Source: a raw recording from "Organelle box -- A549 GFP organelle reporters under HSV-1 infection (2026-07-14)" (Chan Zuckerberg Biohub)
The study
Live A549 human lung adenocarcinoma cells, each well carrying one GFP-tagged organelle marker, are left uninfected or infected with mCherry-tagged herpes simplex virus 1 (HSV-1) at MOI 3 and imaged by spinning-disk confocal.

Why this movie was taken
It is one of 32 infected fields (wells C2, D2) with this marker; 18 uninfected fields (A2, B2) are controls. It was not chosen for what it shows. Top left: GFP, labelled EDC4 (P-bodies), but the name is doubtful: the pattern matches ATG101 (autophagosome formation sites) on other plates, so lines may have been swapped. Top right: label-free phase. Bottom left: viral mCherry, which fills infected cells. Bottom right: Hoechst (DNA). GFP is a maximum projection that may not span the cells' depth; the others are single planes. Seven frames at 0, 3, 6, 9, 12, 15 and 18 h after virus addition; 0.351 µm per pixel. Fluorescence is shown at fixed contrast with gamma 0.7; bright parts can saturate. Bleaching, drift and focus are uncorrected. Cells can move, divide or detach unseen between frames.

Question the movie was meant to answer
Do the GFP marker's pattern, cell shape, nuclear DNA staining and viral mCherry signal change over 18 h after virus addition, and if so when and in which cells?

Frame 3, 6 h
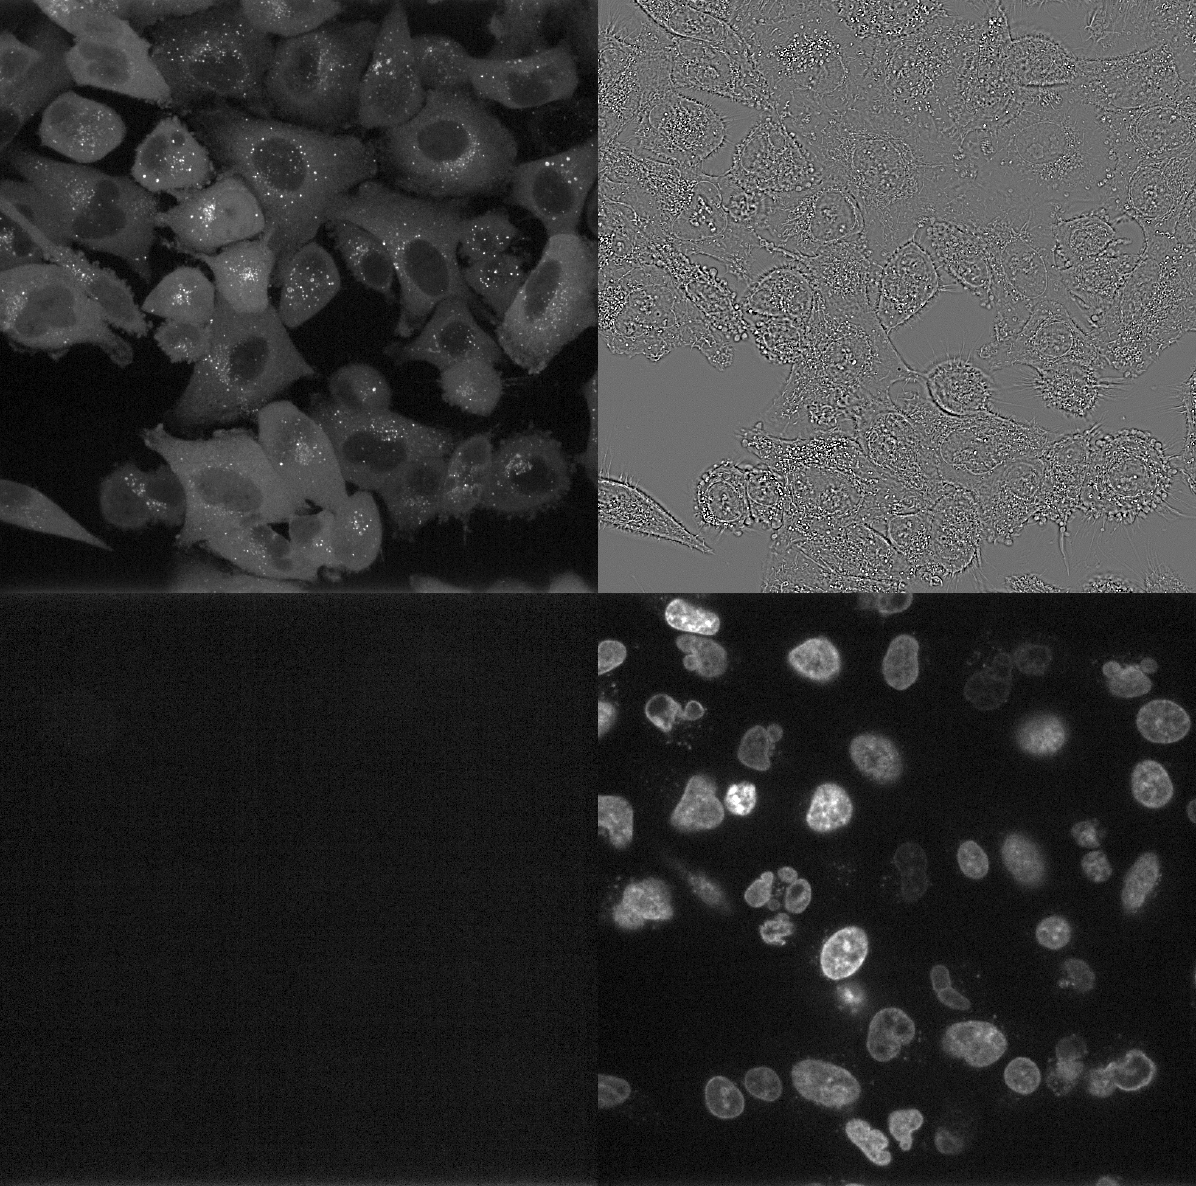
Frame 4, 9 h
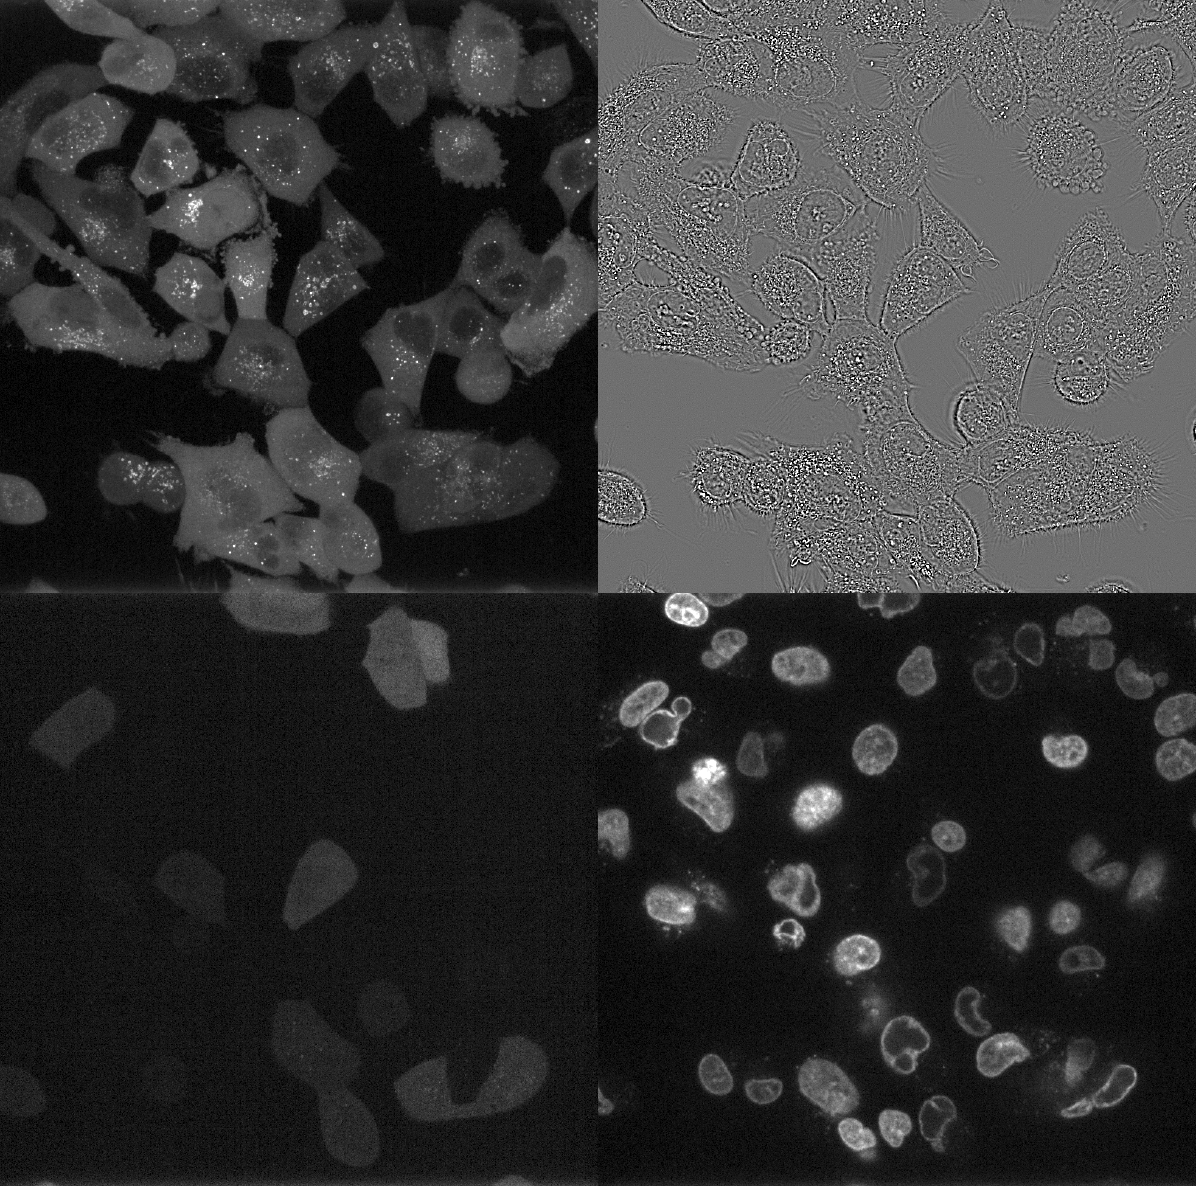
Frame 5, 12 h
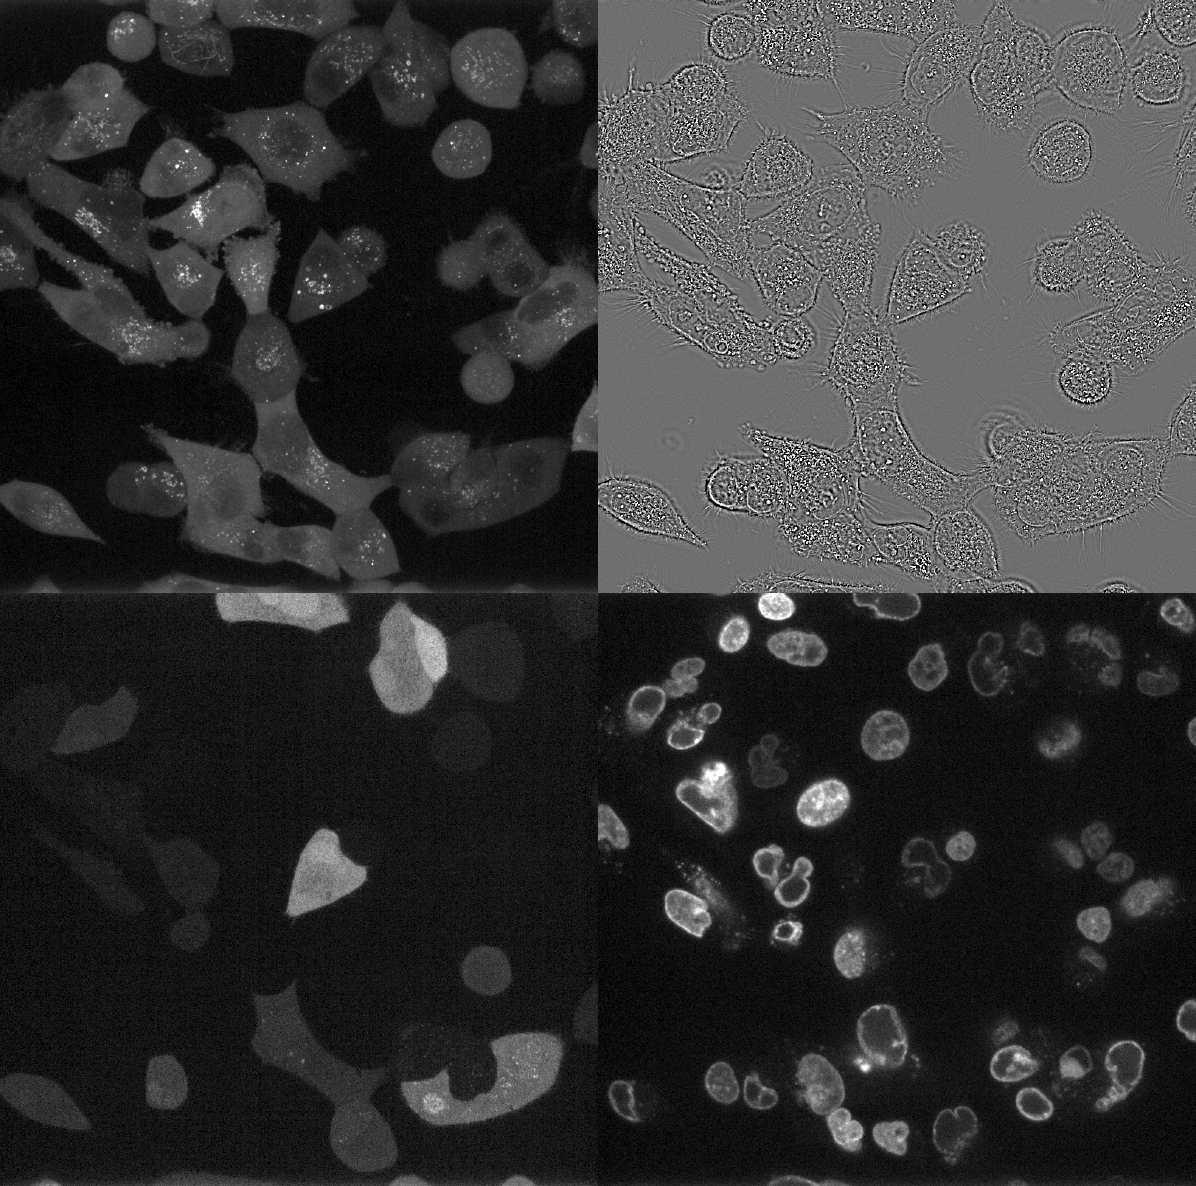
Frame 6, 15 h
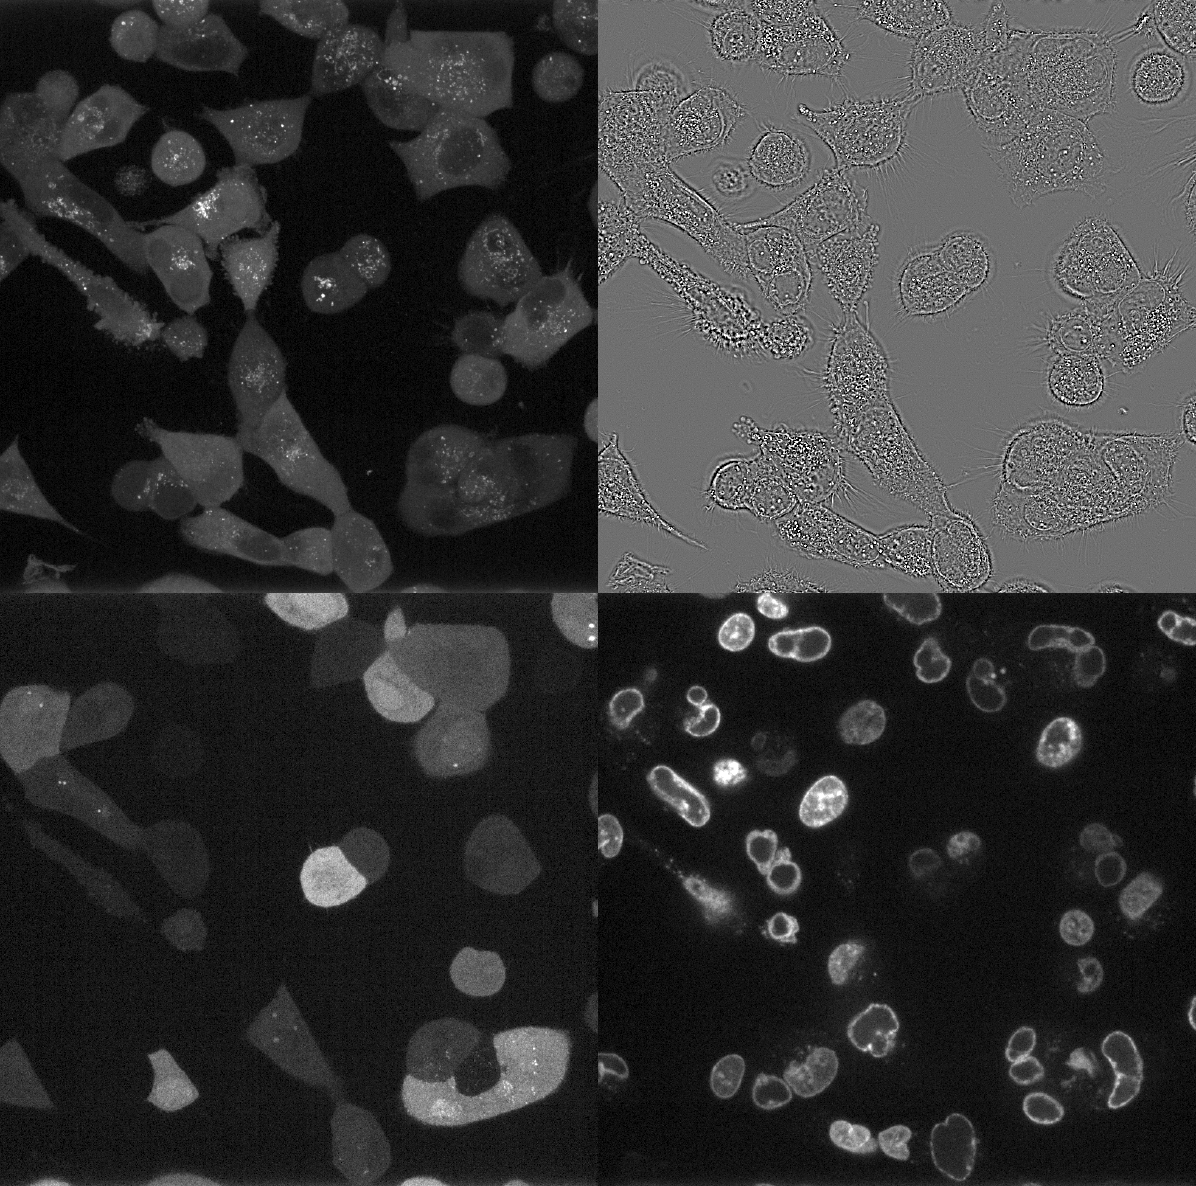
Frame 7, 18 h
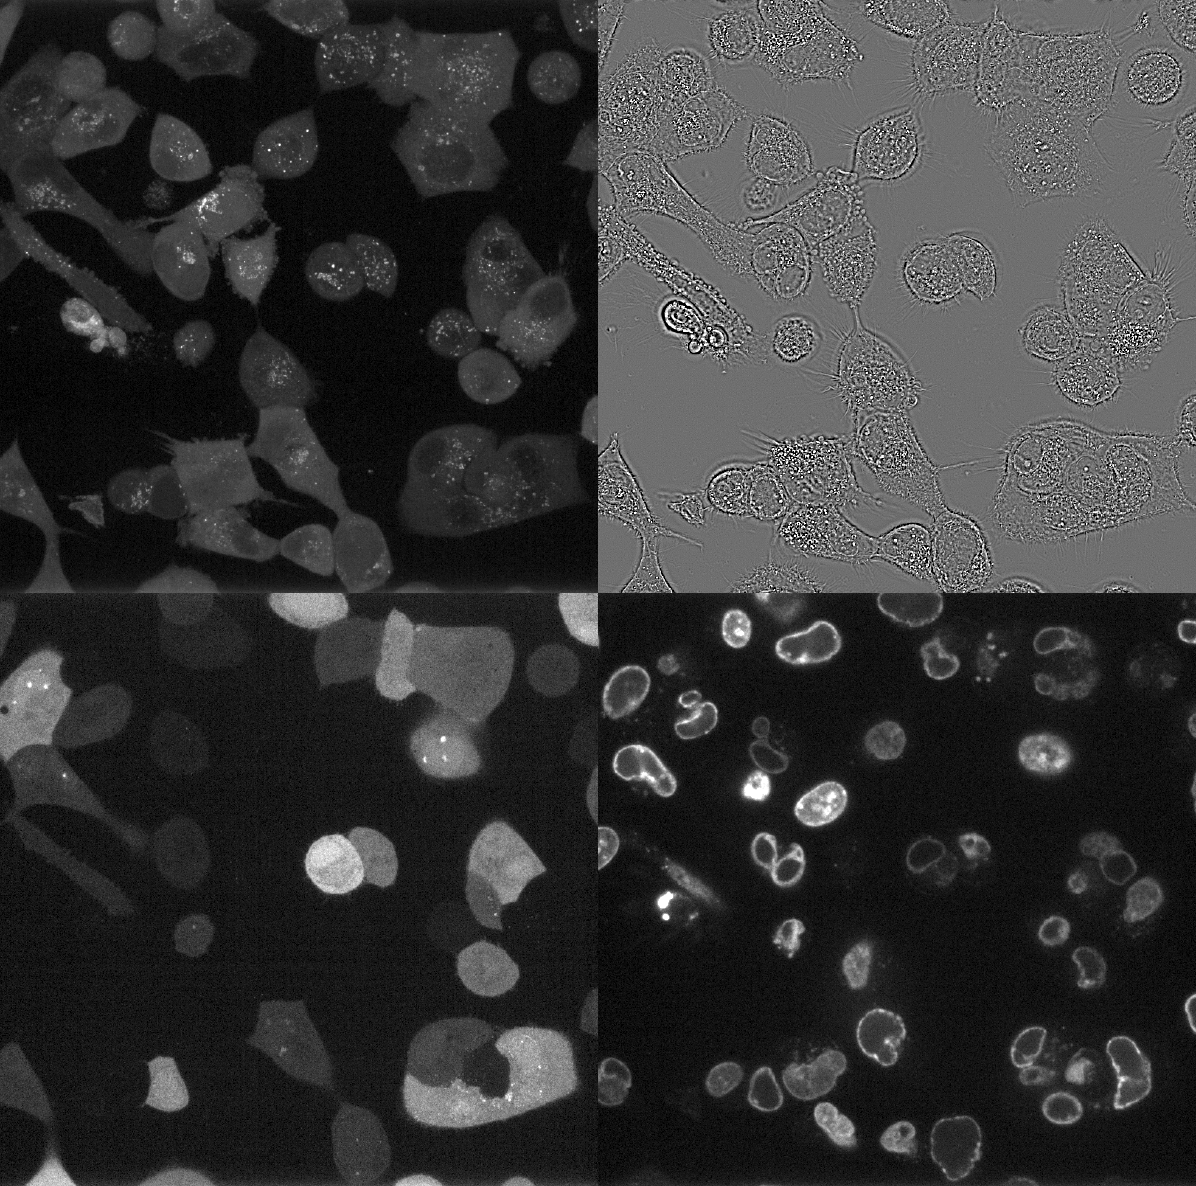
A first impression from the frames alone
Cells with early chromatin rims stay dim in viral reporter, and the examples have small, lobed or satellite nuclei. The upper-left cell has a hollow, rimmed nucleus and the first very faint mCherry at 6 h, then stops gaining reporter and is still dim at 18 h. A cell with several nuclear lobes and one with a single very small nucleus also become strongly rimmed (about 9-12 h) yet stay among the dimmest positive cells. The later-starting triangular cell becomes several times brighter. A chromatin rim is usually read as growing replication compartments, so DNA replication and reporter output seem uncoupled. The shared feature of abnormal nuclei suggests, as a guess, that nuclear volume, ploidy or a damaged nucleus limits late expression, or that a small nucleus shows a rim after little viral replication. Three cells are only enough for a hypothesis.

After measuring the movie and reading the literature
Some infected cells stall dim despite DNA rims
About nine of 32 tracked herpes-infected cells pushed their own DNA to the edge of the nucleus yet nearly stopped gaining the viral red signal while still dim; small nuclei do not explain this, and whether lobed nuclei make it more likely is unresolved.

When HSV-1 replicates its genome, host DNA moves to the nuclear edge, so a hollow, rimmed nucleus is usually taken to mean advanced nuclear infection (abstracts). The first reader saw three rimmed cells that stayed dim in viral mCherry and suspected their odd nuclei.

What cannot be tested comes first: viral DNA was not stained and the reporter's promoter is unknown, so whether replication and expression are uncoupled cannot be judged.

The dim cells are real. The upper-left cell is rimmed at 6 h and levels off at 170-189 units; the multi-lobed cell reaches only 84, while the triangular neighbour climbs to 1,738. The third cell rises slowly to 209 and is not a plateau. Across four infected fields, 10 of 32 tracked cells nearly stopped gaining signal below 450 units; nine of these look rimmed. Using a rim cut that no control nucleus passed (0 of 453), it is 6 of 21. The plateau rule was chosen after seeing the data, and the D2 fields end at 15 h.

The small-nucleus idea does not hold: early nuclear area against 15 h brightness gives rho -0.25, p 0.16, in the opposite direction, and two of the three named cells had average-sized nuclei.

Nuclear shape is unresolved. Bright cells can be lobed, including the triangular cell and an equally early rimmed cell that reached 948; ten of 18 irregular cells did not plateau. Brightness at 15 h did not differ (654 against 756, p 0.54). Yet plateaus were commoner among irregular nuclei: 8/18 against 2/14 (p 0.12), 7/18 against 1/14 with a tighter rule (p 0.05), and 6/14 against 0/7 with strict rims (p 0.06). Lobed nuclei also ranked dimmer in a broader set of 94 cells (p 0.049). Outside the main movie the contrast is 4/11 against 2/13 (p 0.36). Scoring was not truly blind, and no correction was made for several tests.

I therefore favour ordinary variation, at about 60%, with a shape effect at about 25%. Plateau cells may also simply be slower from the start: 9 h brightness predicts 15 h brightness (rho 0.40, p 0.02). An off-plane mCherry slice is not excluded.

The nearest paper I opened shows variable HSV-1 progression live, but its abortive cells stop before replication compartments form (PMC6570482). Another found no correlation of cell size with viral expression (PMC10374626), and division can halt expression (PMC5676043). What is left is a dim stall in cells with rimmed nuclei, seen but unexplained.

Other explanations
The figures overlap.

1. Irregular (lobed or satellite) nuclei favour a stall (first reader, narrowed). For: 8/18 against 2/14; strict 6/14 against 0/7; a field_C_2_6 cell with a satellite nucleus plateaus at 103, 117, 127. Against: triangular and (391,63) cells are irregular and bright; weak outside the main movie; scoring not truly blind. About 25%. As a small-nucleus or ploidy limit: about 5%; area trend is opposite and ploidy was not measured.

2. mCherry plane or thin cells. For: single planes, which may differ between channels; GFP is a projection and a poor thickness measure. At 12 h the small-nucleus cell has less GFP than the triangular one (347 against 398). Against: the two plateau cells' GFP is 364-629 against 291-398; mCherry fills the cells and nuclear rims are sharp. Not excluded; about 8%.

3. Division near infection halts expression (PMC5676043). Possible for the small-nucleus cell only, which is not a plateau cell. About 8%.

4. Slower from the start, not a distinct stall. 9 h mCherry predicts 15 h mCherry (rho 0.40, p 0.02); plateau cells had 60-233 at 9 h against 405 in the (391,63) cell. About 25% as a contributor.

5. Death or lysis by 18 h. The two named plateau cells remain attached with GFP 372-424 at 18 h. About 5%.

6. Bleaching, saturation or a tracking swap. Neighbours rise in the same frames; the ten tracks look consistent on inspection. About 3%.

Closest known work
- PMC6570482 (opened, passages), nearest. Same: live single-cell HSV-1, variable onset and rate, and cells that stall. Differs: HDFn, ICP4-YFP; its abortive cells stop before replication compartments.
- PMC5676043 (opened, passages). Same: variable lag, slope and total reporter; 70% of dividing cells show no additional expression after mitosis. Differs: no chromatin rim.
- PMC10374626 (opened, passages). Same: cell size showed no correlation with HSV-1 gene expression; the study includes A549. Differs: fixed cells, cell size rather than nuclear shape; the cited size panel is HeLa, and I did not see the supplements.
- PMC12153267 (opened, passages). Late-protein output is heterogeneous, with a threshold for progeny; sorted populations.
- PMC7948757 (opened, passages). Dual IE/late reporter, heterogeneous stages.
- PMC5473834, PMC5378911, PMC6832731 (not opened; abstracts). Chromatin marginalization in HSV-1.
- One search on multinucleated, micronucleated or polyploid cells and herpesvirus permissiveness found no match.
Left as new: same-cell dim plateau together with a rimmed nucleus (9 of 32 by eye), and an unproven lean towards irregular nuclei.

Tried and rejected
- Withdrawn: two dim cells I called large-nucleus counterexamples. One, (357,553), measured only 738-1,059 px at 0-6 h and 2,977 px late; both were scored irregular. They do not argue against shape. Better exceptions are regular-nucleus plateau cells 3 (rimmed, index up to 1.15) and 10 (not rimmed by eye).
- All-positive cross-section (n = 94): area rho 0.21, p 0.047, and lobed nuclei dimmer, p 0.049. The area trend is absent in rimmed nuclei (rho -0.14, p 0.39), as is the lobed difference (p 0.85). Mixed stages; kept as evidence against my reading.
- Fields disagree: field_D_2_6 rimmed nuclei rho 0.94 for area (n = 6), main -0.46 (n = 11).
- GFP: lower in brighter cells in two fields (rho -0.46, p 0.02; -0.38, p 0.04), not among tracked cells (rho -0.21, p 0.24; plateau 430 against 337, p 0.19).
- Dim nuclei can be under-segmented: the triangular nucleus measures 740 px at 6 h but 1,501-1,686 px at 0-3 h.
- Shape gallery hid mCherry but I recognised several main cells, and it showed some later rim frames. Five scores were ambiguous; without them 7/15 against 2/12, p 0.22.
- Fields may overlap; cells are not independent.

Could the data form produce it? mCherry and Hoechst are single planes, not projections. An off-plane slice could dim a cell, 3 h sampling can hide events, gamma and 8-bit clipping compress bright values. Gamma was inverted and the tenfold gap between neighbours in one frame survives, so display scaling alone is unlikely.

